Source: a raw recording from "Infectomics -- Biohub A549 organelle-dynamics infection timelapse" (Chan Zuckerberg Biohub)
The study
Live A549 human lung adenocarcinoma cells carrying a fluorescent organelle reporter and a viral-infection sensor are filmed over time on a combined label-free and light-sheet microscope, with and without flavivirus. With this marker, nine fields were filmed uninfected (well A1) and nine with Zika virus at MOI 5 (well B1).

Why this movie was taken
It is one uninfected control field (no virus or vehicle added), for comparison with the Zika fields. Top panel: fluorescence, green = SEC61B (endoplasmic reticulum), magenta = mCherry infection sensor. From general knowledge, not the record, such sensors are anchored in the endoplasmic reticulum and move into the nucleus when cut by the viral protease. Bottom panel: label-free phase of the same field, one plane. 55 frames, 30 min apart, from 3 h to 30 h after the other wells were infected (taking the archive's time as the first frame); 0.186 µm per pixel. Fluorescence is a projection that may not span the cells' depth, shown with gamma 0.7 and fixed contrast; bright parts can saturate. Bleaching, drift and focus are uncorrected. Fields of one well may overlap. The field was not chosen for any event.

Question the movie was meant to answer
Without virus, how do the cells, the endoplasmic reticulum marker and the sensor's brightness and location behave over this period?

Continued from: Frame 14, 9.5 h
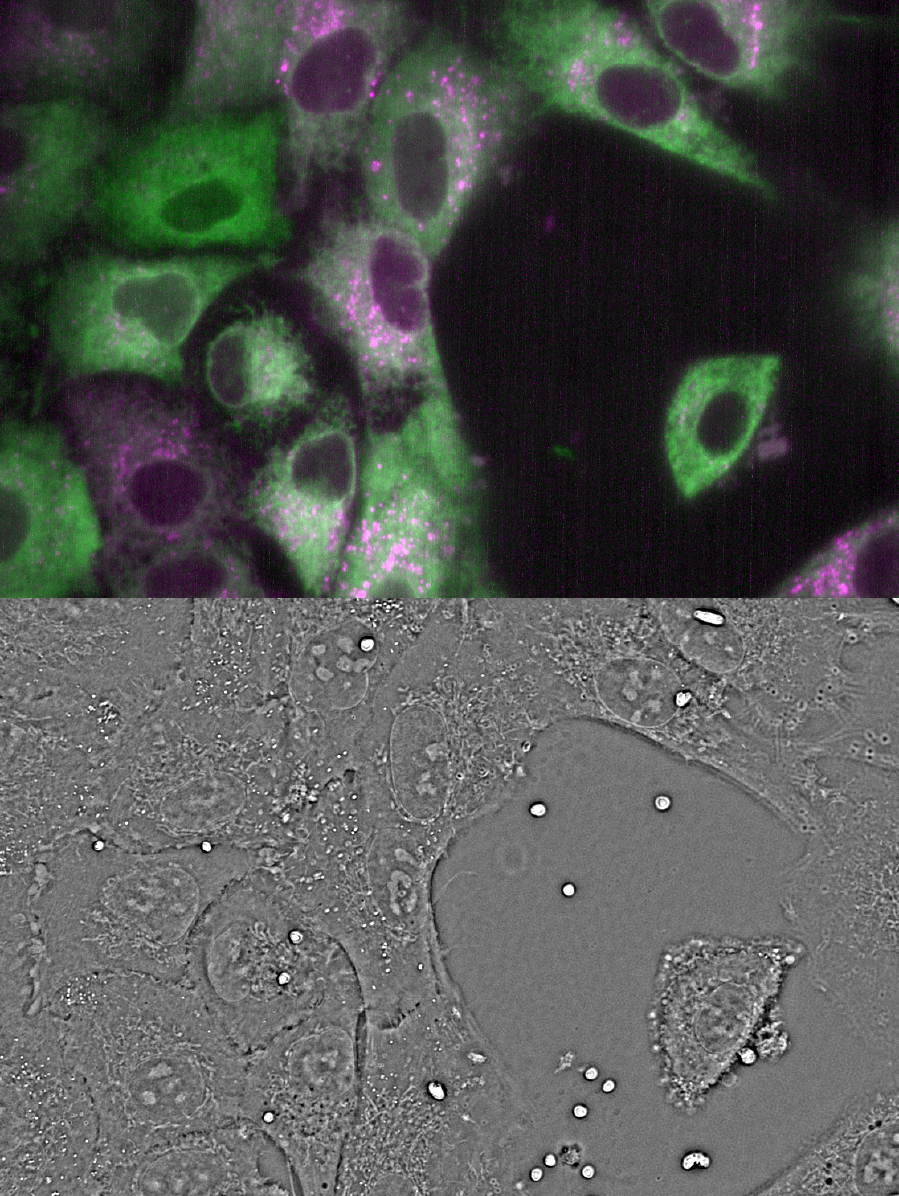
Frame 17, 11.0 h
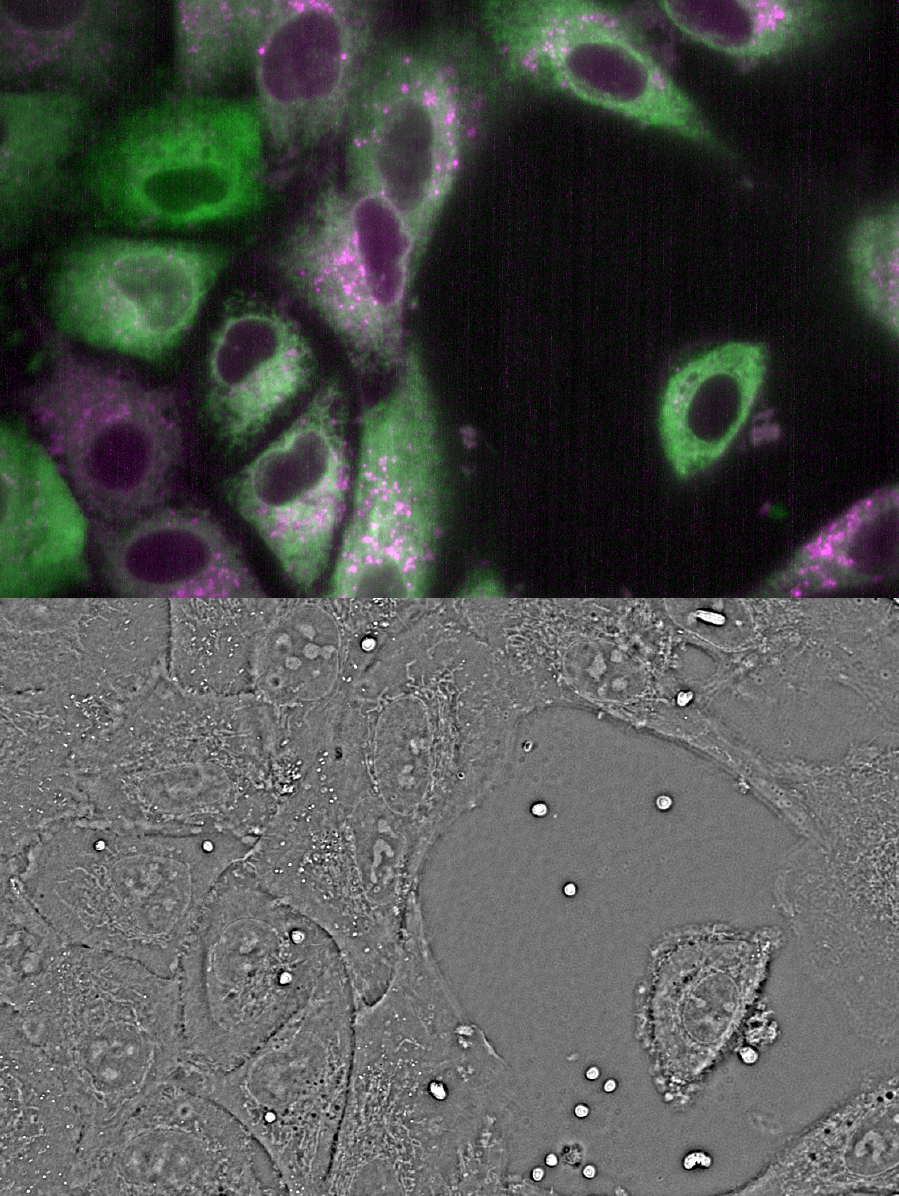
The upper-left second-division daughter keeps turning its interior: its dense ER swings through 10.0 and 10.5 h to face the sister, while the nucleus ends on the far side. Since 8.0 h the nucleus–ER axis has nearly reversed, so this probably reflects sustained microtubule and dynein forces rather than the one-off quarter turn I described. Its sister holds its old axis, so both daughters now point the same way, across a straighter, clearer border in phase.

The sister's nucleus gains a notch on the side away from its dense ER. Organelle crowding alone therefore cannot explain such dents; cytoskeletal tension or soft, excess envelope could. The lower first-division daughter's cleft opens into a long, wavy-edged nucleus by 10.5–11.0 h, which suggests a reversible fold rather than fragmentation.

Across the gap, a neighbour pushes a thin lobed lamella toward the isolated cell, which stays compact and undivided. Nuclear sensor tint stays at baseline, at about half the signal of the surrounding cytoplasm. At 11.0 h both markers dim together by about a fifth across the whole field, which points to illumination or imaging depth rather than a response of the cells. The puncta remain cytoplasmic.

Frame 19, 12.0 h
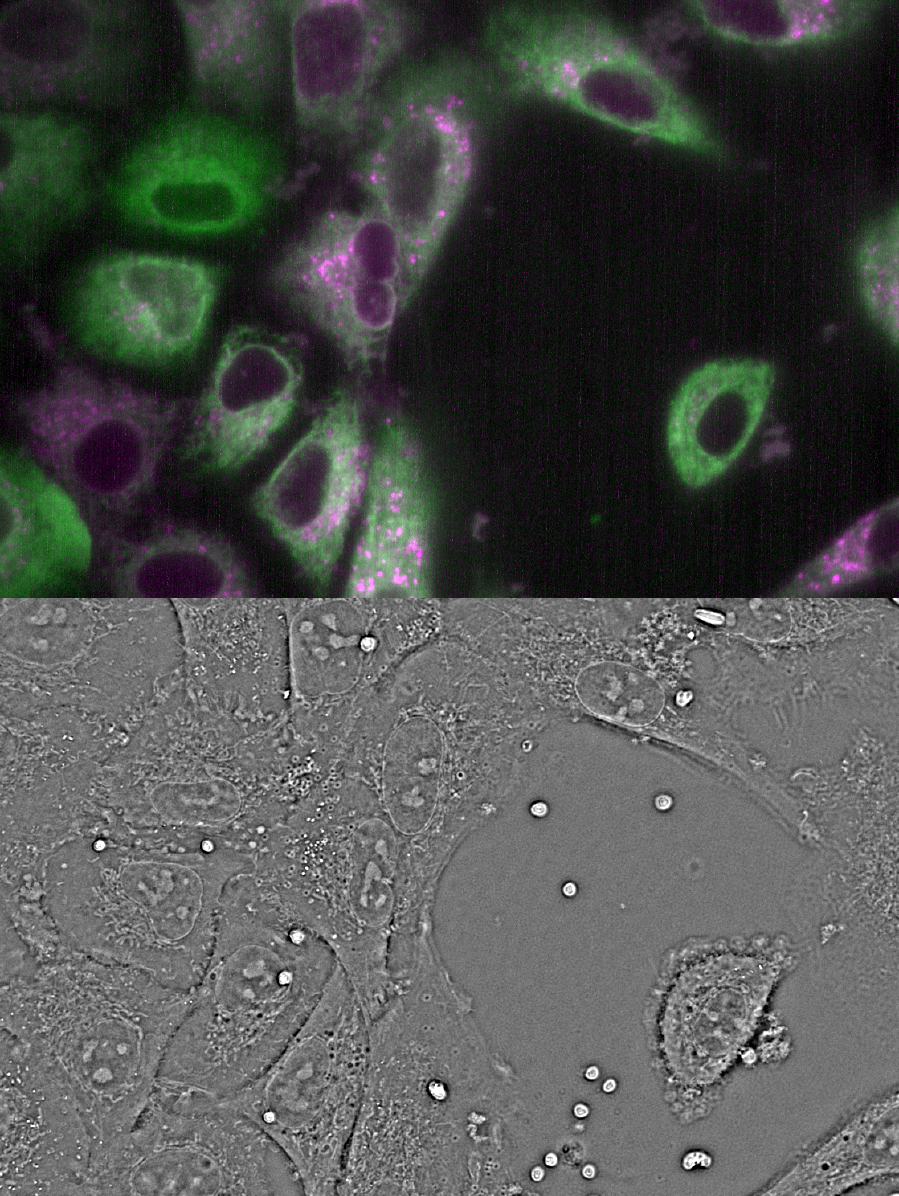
The lower first-division daughter's nucleus is being pinched back into two lobes: its wavy outline gains a waist by 11.5 h, and by 12.0 h SEC61B-positive membrane runs between two rounded lobes, each containing nucleoli in phase. Their return roughly eight hours after division suggests that lobed reassembly left a lasting weak point, which cytoskeletal forces repeatedly open and close. A thin chromatin connection may remain, so my preference for a reversible fold over fragmentation is now less secure. Both lobes keep only the faint sensor tint, with puncta outside.

The lower-right second-division daughter has now begun reorienting too. Its nucleus tilts upright and loses its notch, while ER and sensor puncta shift to the flank away from the sister, so its axis was not fixed, only slower to turn. Its sister's nucleus looks larger and less indented, consistent with continued G1 growth.

The isolated cell extends a lobed, ER-poor fringe around much of its margin, probably ruffles or blebs, as its ER-filled body rounds out.

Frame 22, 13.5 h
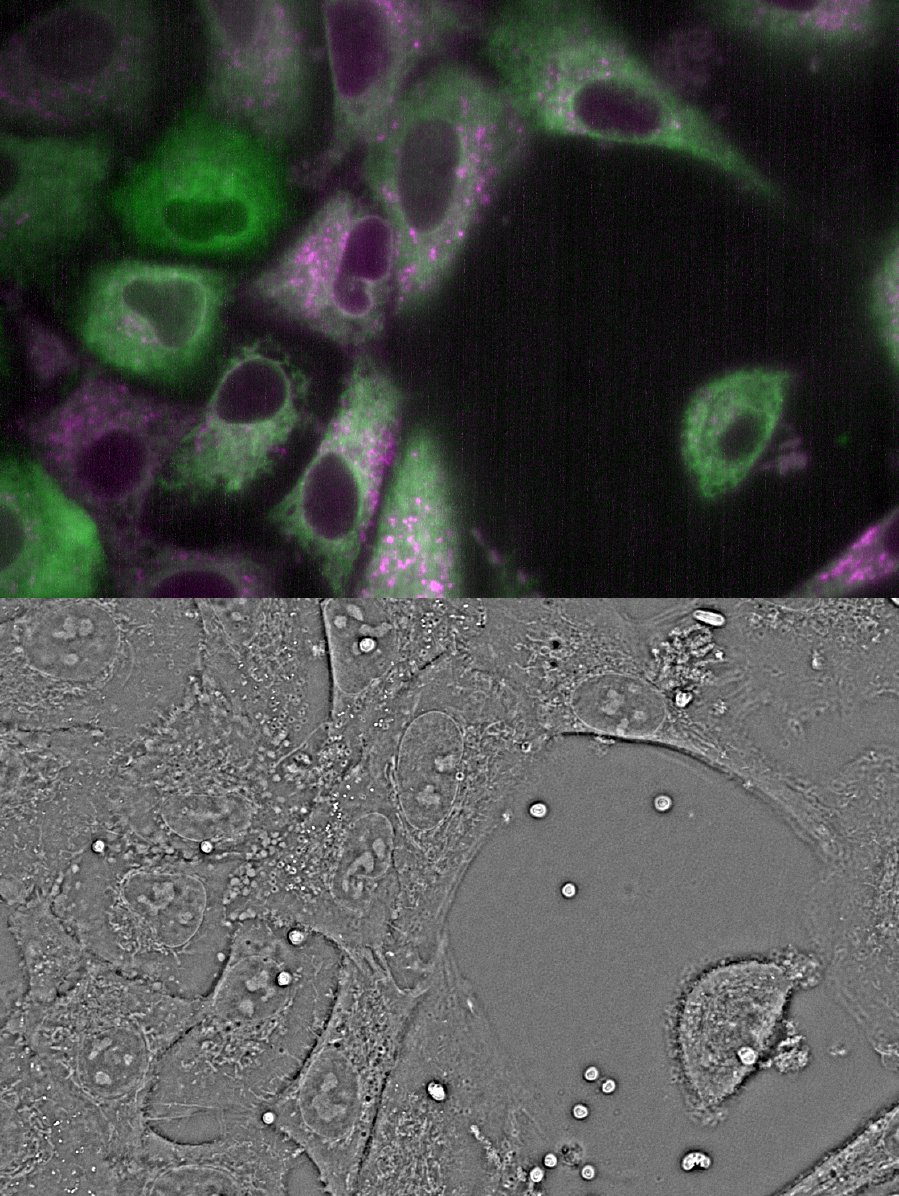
The lower first-division daughter's nucleus keeps remodelling rather than splitting. The SEC61B-positive membrane between its lobes is barely evident at 12.5 h, returns at 13.0 h, and by 13.5 h curls into a comma-shaped nucleus with one large and one small lobe that appear continuous. This favours a mobile deep fold and eases my 12.0 h concern about fragmentation.

The brightest SEC61B cell, undivided in this movie, develops a bean-shaped nucleus by 13.0 h and keeps it, dented where ER is broadest. Recent mitosis is therefore not required for nuclear folding; local cytoskeletal forces probably contribute.

The lower-right second-division daughter elongates along its neighbour: its nucleus becomes a smooth oval toward one end, while ER and sensor puncta extend to the other. This continues its repolarization.

The isolated cell has withdrawn much of its lobed fringe, and its nucleus looks smaller and less distinct, perhaps because the cell has thickened or left focus. Sensor puncta remain cytoplasmic, and nuclear tint stays at baseline even in the folded nuclei.

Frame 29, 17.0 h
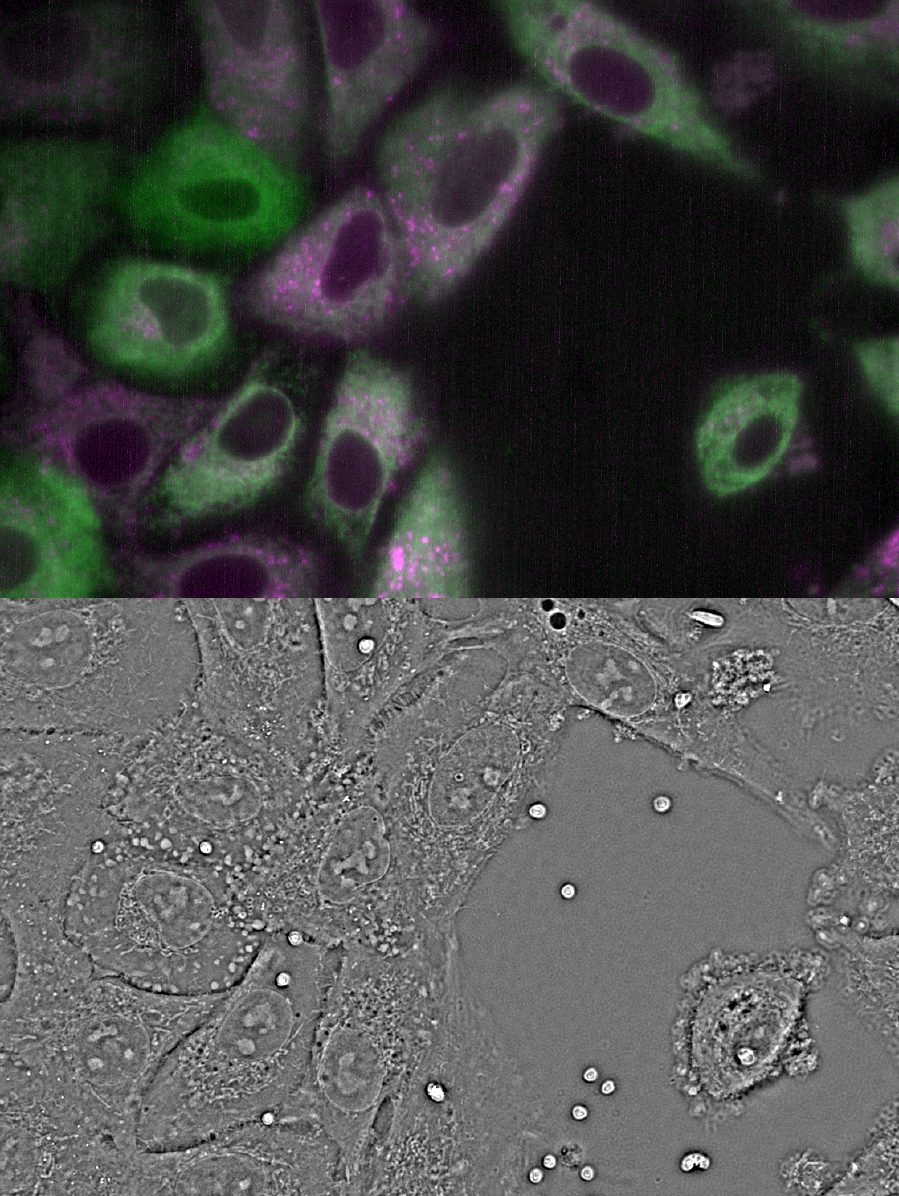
A third division takes place at the far edge of the gap. The cell there has rounded on radiating retraction fibres by 16.0 h and is still round at 16.5 h; by 17.0 h two separate SEC61B-positive bodies lie in its place. Their lobed, blebbing margins already push onto the free substrate, as expected of cortex relaxing during respreading. Both are cut by the field edge, so their nuclei cannot be judged for sensor.

The lower first-division daughter unfolds its nucleus: the comma's tail shrinks to a hook by 14.5 h, and a smooth elongated outline holds from 16.0 h. This strengthens the case for a reversible fold. The brightest SEC61B cell's bean-shaped nucleus has also relaxed to an oval, so its dent was temporary too.

Interphase cells within the sheet change at their borders: from about 14 h rounded, refractile bleb-like bodies line the margins of the brightest cell and its neighbours, densest around 15.5–16.5 h. Contractile blebbing or shed vesicles are both possible; these cells are not dividing.

The isolated cell's dark phase inclusions, just detectable at 12.5–13.0 h, enlarge and multiply around 15–16.5 h, perhaps as lipid droplets or vacuoles, and it regrows its lobed fringe. Its nucleus is distinct again, so the earlier shrinkage was probably optical. Elsewhere, sensor puncta stay cytoplasmic and nuclear tint stays at baseline.

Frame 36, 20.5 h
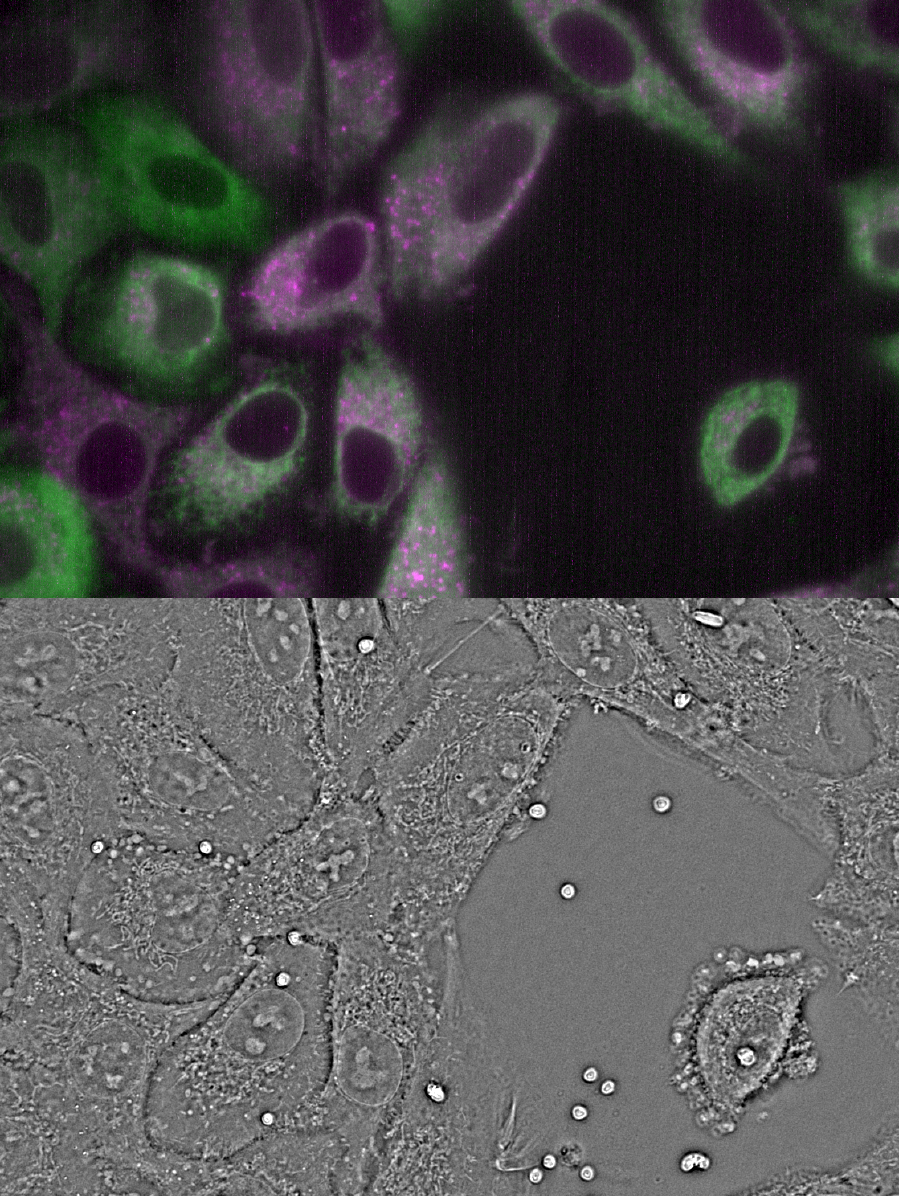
A fourth mitosis probably takes place in the weakly SEC61B-positive cell at the sheet's outer edge, beside the brightest cell. It contracts by 17.5 h and by 18.0 h is a compact, sharply bordered body with no clear nuclear area. By 19.0 h a flattened cell lies there with an ER-bounded nucleus, which then enlarges and shows nucleoli. Any sister lies outside the field, so division itself is not shown. The new nucleus does not fill with sensor. At the third division site, one daughter has spread enough to show a sensor-poor nucleus too.

In the lower first-division daughter, sensor puncta gather on the side away from the gap, perhaps by microtubule transport, while its nucleus shortens without refolding.

A sensor-rich cell advances into view along the gap, where sensor-positive granular debris was; it may have covered or engulfed it. The isolated cell keeps cycling its lobed fringe, but its dark inclusions fade, favouring transient vacuoles or a focus effect over stable lipid.

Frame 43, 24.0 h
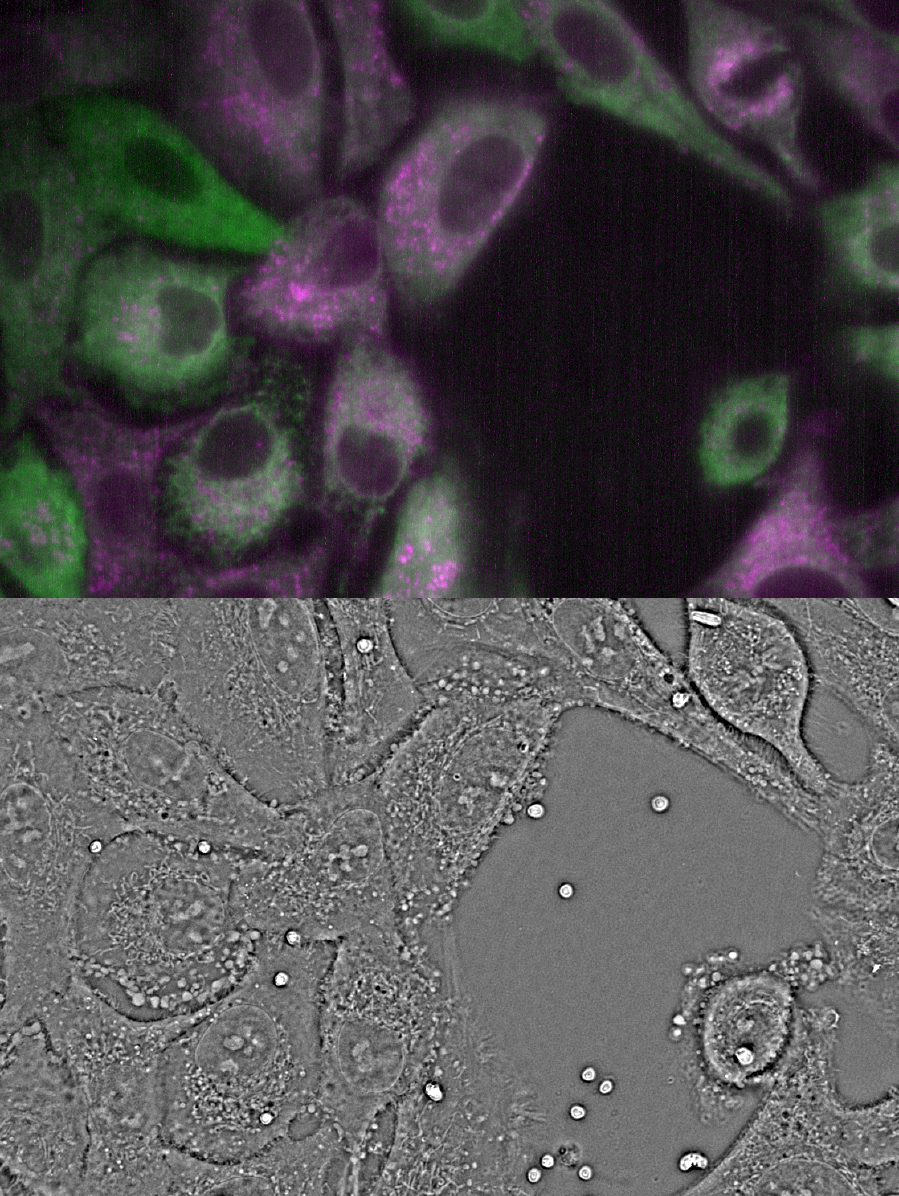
A fifth mitosis is under way at the gap's upper margin, in the sensor-rich cell that entered over the granular debris by 20.5 h. This cell still had an ER-bounded nucleus at 23.5 h; by 24.0 h it has contracted into a thick body with tapered ends, and a straight bar poor in SEC61B and sensor crosses its middle. The bar is probably a metaphase plate seen edge-on, with the spindle excluding ER from the chromosomes. Sensor signal concentrates on both sides, supporting spindle-pole gathering, and does not fill the bar, so another open mitosis gives no cleavage-like signal.

A strongly SEC61B-positive cell, cut by the field edge away from the gap, retracts at 23.0 h and is rounder on retraction fibres at 23.5 h, its nuclear area reduced to an ill-defined dark centre; it flattens by 24.0 h. It probably divided too, but no sister is visible.

A different sensor-rich cell, from the opposite side of the gap, migrates in from 22.5 h behind a ruffled lamella, its tip reaching the isolated cell's side, where the sensor-positive vesicles are no longer distinct; uptake is possible but unproven. The isolated cell becomes smaller and rounder but stays undivided.

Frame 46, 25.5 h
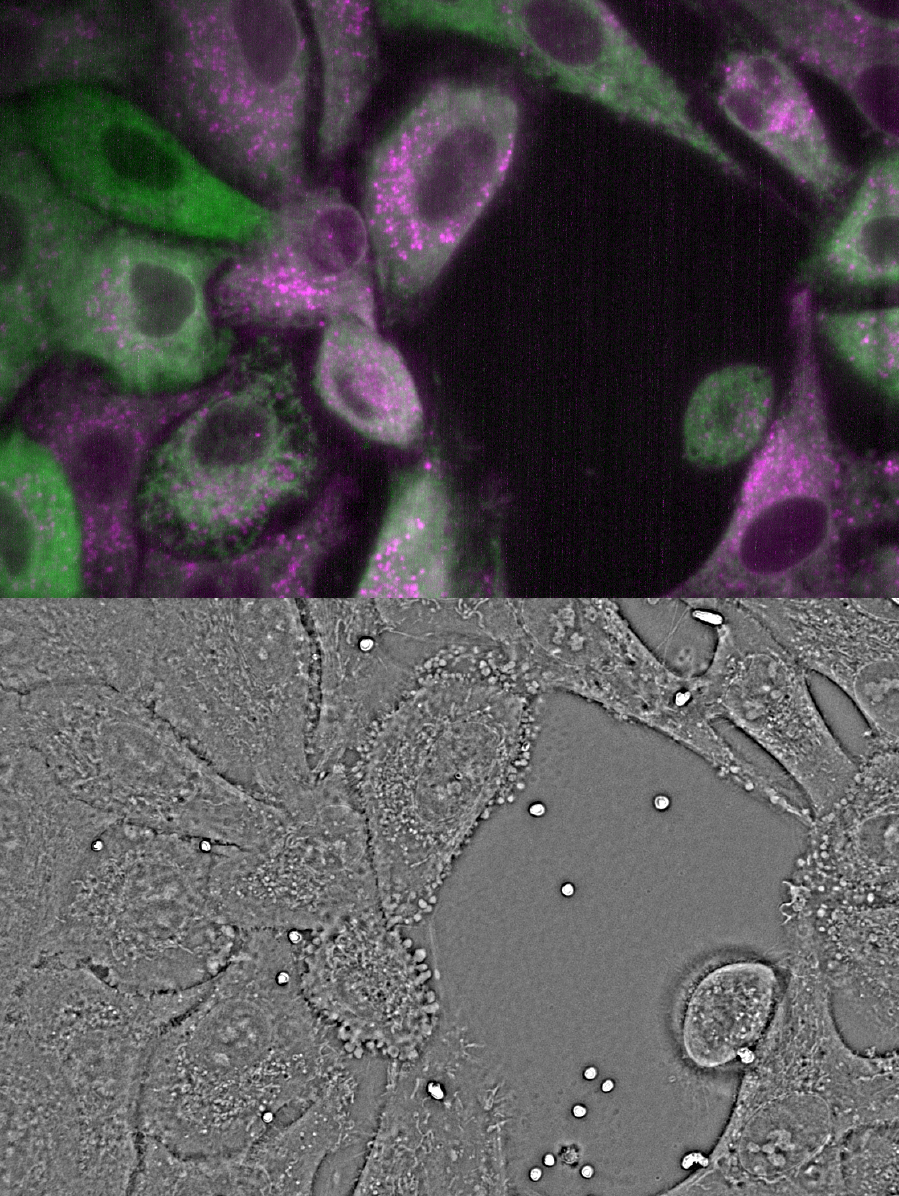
The fifth mitotic cell passes from metaphase to mitotic exit, though the moment of division is uncertain. Its straight, SEC61B-poor bar gives way by 24.5 h to a round body, about 15 µm across, on retraction fibres; this could be one daughter or the same cell now fully rounded, since whole mitotic cells here are not much larger. By 25.0 h a round nuclear area with clustered sensor puncta beside it has appeared, and by 25.5 h the cell has flattened around a lobed nuclear area. No sister can be identified; one could lie beyond the field edge. The new nucleus does not fill with sensor.

The lower-right second-division daughter contracts abruptly after 25.0 h. Its rimmed nucleus becomes an ill-defined, elongated ER-poor zone, and blebs ring its margin. Mitotic entry and stress-driven contraction are both possible.

The isolated cell also loses its nuclear outline from 25.0 h, and by 25.5 h its fringe and neighbouring vesicles are gone, leaving a smooth, rounded body. Mitotic rounding or detachment are both possible.

Sensor puncta look brighter and coarser in the large gap-edge cell and across the field from 24.5 h. The gap-edge cell's total sensor signal rises only about 5% in that half hour while its puncta peaks rise by nearly half, so sharper imaging explains most of the change. Its nuclear tint stays low. Puncta brightness can therefore shift without cleavage-like relocation.

